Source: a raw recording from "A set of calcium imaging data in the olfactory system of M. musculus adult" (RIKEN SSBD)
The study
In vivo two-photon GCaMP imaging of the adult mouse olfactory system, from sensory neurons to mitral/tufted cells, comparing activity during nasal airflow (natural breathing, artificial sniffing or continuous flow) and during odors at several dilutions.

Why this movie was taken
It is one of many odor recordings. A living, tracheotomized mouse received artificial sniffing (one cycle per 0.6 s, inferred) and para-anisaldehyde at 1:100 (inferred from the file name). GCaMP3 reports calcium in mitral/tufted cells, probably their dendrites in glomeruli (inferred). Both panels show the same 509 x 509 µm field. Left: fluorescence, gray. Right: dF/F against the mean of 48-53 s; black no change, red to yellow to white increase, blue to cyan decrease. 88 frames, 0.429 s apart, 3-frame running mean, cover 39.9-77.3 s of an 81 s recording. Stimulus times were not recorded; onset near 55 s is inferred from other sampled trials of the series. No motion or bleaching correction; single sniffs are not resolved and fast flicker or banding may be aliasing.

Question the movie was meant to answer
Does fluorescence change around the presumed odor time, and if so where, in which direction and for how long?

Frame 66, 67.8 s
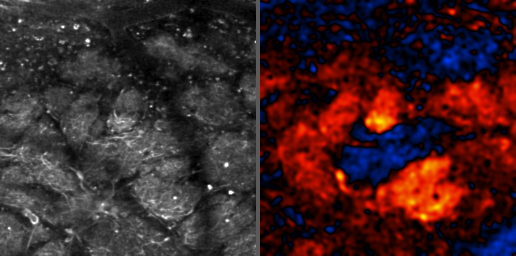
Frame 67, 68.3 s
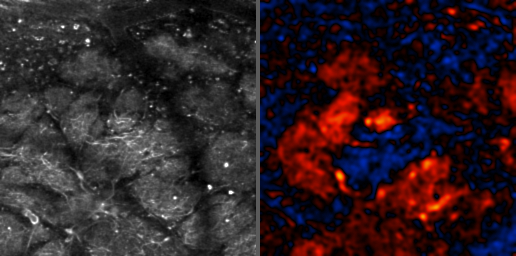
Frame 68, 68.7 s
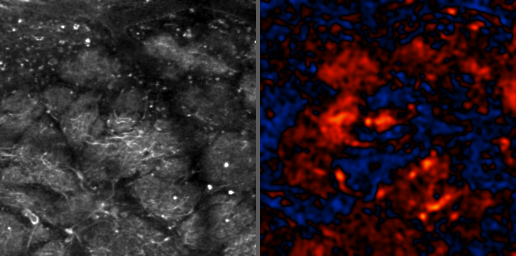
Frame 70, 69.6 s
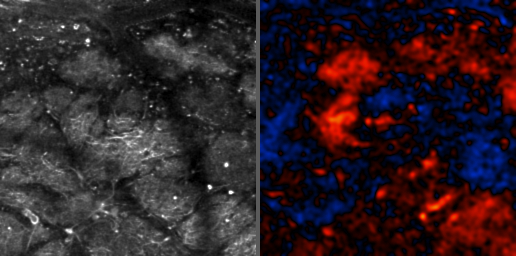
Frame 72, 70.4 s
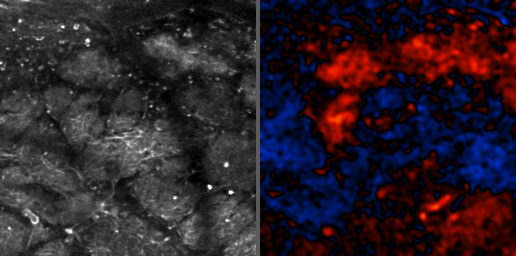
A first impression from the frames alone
Two glomeruli gain calcium when the odor response collapses and stay raised for many seconds. Seen: as the strongest channels lose calcium (67.4-68.7 s), these two tufts brighten and stand out. The lower one fades unevenly after about 71 s, while the upper stays raised to about 76 s. Known: GCaMP3 clearance alone should not produce a rise after offset or last this long. Inference: this is an off-response, either release from lateral inhibition that had been cancelling input, or a late sensory response. Slow odorant desorption from mucosa is another option. The earlier notes report the same gains in sibling trials, which makes chance unlikely. The two tufts fade at different rates, which suggests separate receptor channels rather than one shared drift.

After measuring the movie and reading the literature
Some smell units brighten after the odor stops
When a roughly 12-second odor ends, two patches of the mouse smell centre (one of them not the first reader's) brighten beyond their level during the odor, in three of three trials from one field, for about 5 seconds in one patch and at least 8 in the other; the cause is untested, and this kind of after-odor response is already known in mice.

What was not tested comes first. There is no blank trial, valve time or flow record here, so the cause of the effect is open. All three trials share one field and one odor.

The odor drives most of the field until about 67 s. The first reader saw two tufts gain calcium as that drive collapsed and stay raised. I linearised the gray panel, registered it and compared odor end with the seconds after it, averaging over about two cycles of the aliased sniff ripple.

The upper tuft gains in three of three trials: +0.13 to +0.16 dF/F at 69-72 s over an odor level of 0.12-0.17. By 74-76 s only +0.02 to +0.05 of that remains, although the tuft is still 0.16-0.21 above its pre-odor baseline.

The lower tuft does not behave as claimed. Its top half falls and its bottom half gains +0.11 to +0.16. As a whole it gains 0.02-0.07, and it is below its odor level by 71-74 s in all three trials. It stands out largely because its surroundings darken. A larger gain, not named by the reader, is in the upper-right region: +0.23 to +0.27, and still +0.15 to +0.20 at 74-76 s. The lower-right corner shows no consistent gain.

Processing is not the source. Frame averaging blurs time by under half a second, clipping is negligible, and leaving out bright puncta changes little. Shifts are below 0.4 pixel. A small focus or blood-volume contribution cannot be excluded, because bright spots rise 0.01-0.05. Indicator decay is too fast: the brightest channel clears by 68.7 s.

An OFF response is thus shown; release from inhibition is only inferred. For it, the central glomerulus is suppressed until offset and then recovers. Against it, the centre does not overshoot, left and right glomeruli end about 0.1 below baseline, and the upper tuft was excited, not suppressed, during the odor. Two rivals remain. The sniff ripple is larger after offset than at baseline, which fits lingering odorant or unmasked airflow input. The upper-right region is already raised at the first frame in all trials, which fits a flow change. Different fade rates do not show separate receptor channels, since the lower region mixes signals.

The record is silent, and the source paper, whose Figure S4A-S4B may plot these trials, was not reachable. The nearest paper I opened, PMC13066794, already reports mitral/tufted glomerular OFF responses lasting seconds in awake mice. What remains new is the preparation, the long odor and the weak ON-OFF inversion: a repeatable new case of a known kind.

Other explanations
1. Residual odorant falling through the optimum of sensitive, non-monotonic glomeruli (about 22%). FOR: aliased sniff ripple (0.66-0.67 Hz, expected 0.66) is higher after offset (0.030-0.037) than at baseline (0.013-0.023) in both tufts, 3/3; such concentration curves exist (PMC11908152). AGAINST: strongest channel clears by 68.7 s, though a more sensitive one could outlast it. The ripple also fits unmasked airflow input, so it does not decide.
2. Airflow or mechanosensory step at valve switching (about 18%, chiefly upper-right). FOR: that region is already +0.15 to +0.22 at the first frame (39.9 s), 3/3; post-odor and early pre-odor maps correlate at 0.42/0.45/0.12. AGAINST: upper is only +0.01 to +0.05 and lower-bottom -0.07 to +0.04 at that frame. No flow record.
3. Clearance of the odor response alone: explains the top half of the lower tuft; rejected for the upper tuft and upper-right region.
4. Focus drift or blood-volume change (about 8%): a slow sub-pixel shift and a background dip of up to 0.11 accompany the odor in 3/3 trials. Top background changes by about 0.01-0.03 from offset to 70 s, and bright spots rise by about 0.01-0.05 between windows (SEM about 0.02), which is up to about a third of the upper gain, so a small contribution is possible. It would not raise and lower adjacent glomeruli with their outlines.
5. Slow sensory-terminal response or cortical feedback: not testable here (remainder).

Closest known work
PMC13066794 (nearest; passages read; iScience 2026): two-photon imaging of mitral/tufted glomeruli in awake mice; OFF responses after odor offset, anticorrelated with ON, odor information lasting many seconds; release of inhibition proposed, mechanism not defined. Same: glomerular mitral/tufted OFF signals lasting seconds. Left as new here: only the preparation (tracheotomized, artificial sniffing, GCaMP3, about 12 s odor) and that the gaining upper tuft was also weakly ON; ON-OFF pixel-block correlation is only -0.06 to -0.18 in 3 trials.
PMC3578271 (passages read): OFF calcium responses in juxtaglomerular neurons, shifting with odor duration; other cell class.
PMC11908152 (passages read): non-monotonic concentration responses of mitral/tufted glomeruli; no offset data in those passages.
PMC8059884 (passages read): some glutamate signals onto mitral/tufted dendrites return slowly after offset, supporting a late-input rival.
PMC8127944 (passages read): plume tracking, offset excluded.
PMC3761593 (Patterson 2013, odor afterimage; cited in PMC8059884): tried, not open.

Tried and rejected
Processing of the raw data: the 3-frame mean only smears timing by about 0.4 s and cannot create a step lasting seconds. It does leave an aliased sniff ripple; averaging over about two cycles shrinks the upper step from 0.15-0.19 to 0.13-0.16 and does not remove it. Gamma and 8-bit contrast were inverted, with negligible clipping. Detector offset is not subtracted, so dF/F sizes are uncertain, but the sign holds in counts (upper about 41 at odor end to 46 after). The 48-53 s baseline flatters nothing in the gain, which is after minus odor end. The excerpt ends at 77.3 s, so full decay is unseen. In the color panel, the fall of neighbours makes the lower tuft stand out more than its own gain warrants.
Also rejected: lateral motion; bright puncta (without them upper +0.167/+0.144/+0.154); bleed-through from falling neighbours, as the gap between tufts falls 0.08-0.20; lower-right corner as a gainer (inconsistent); fade rates as evidence for separate receptors.

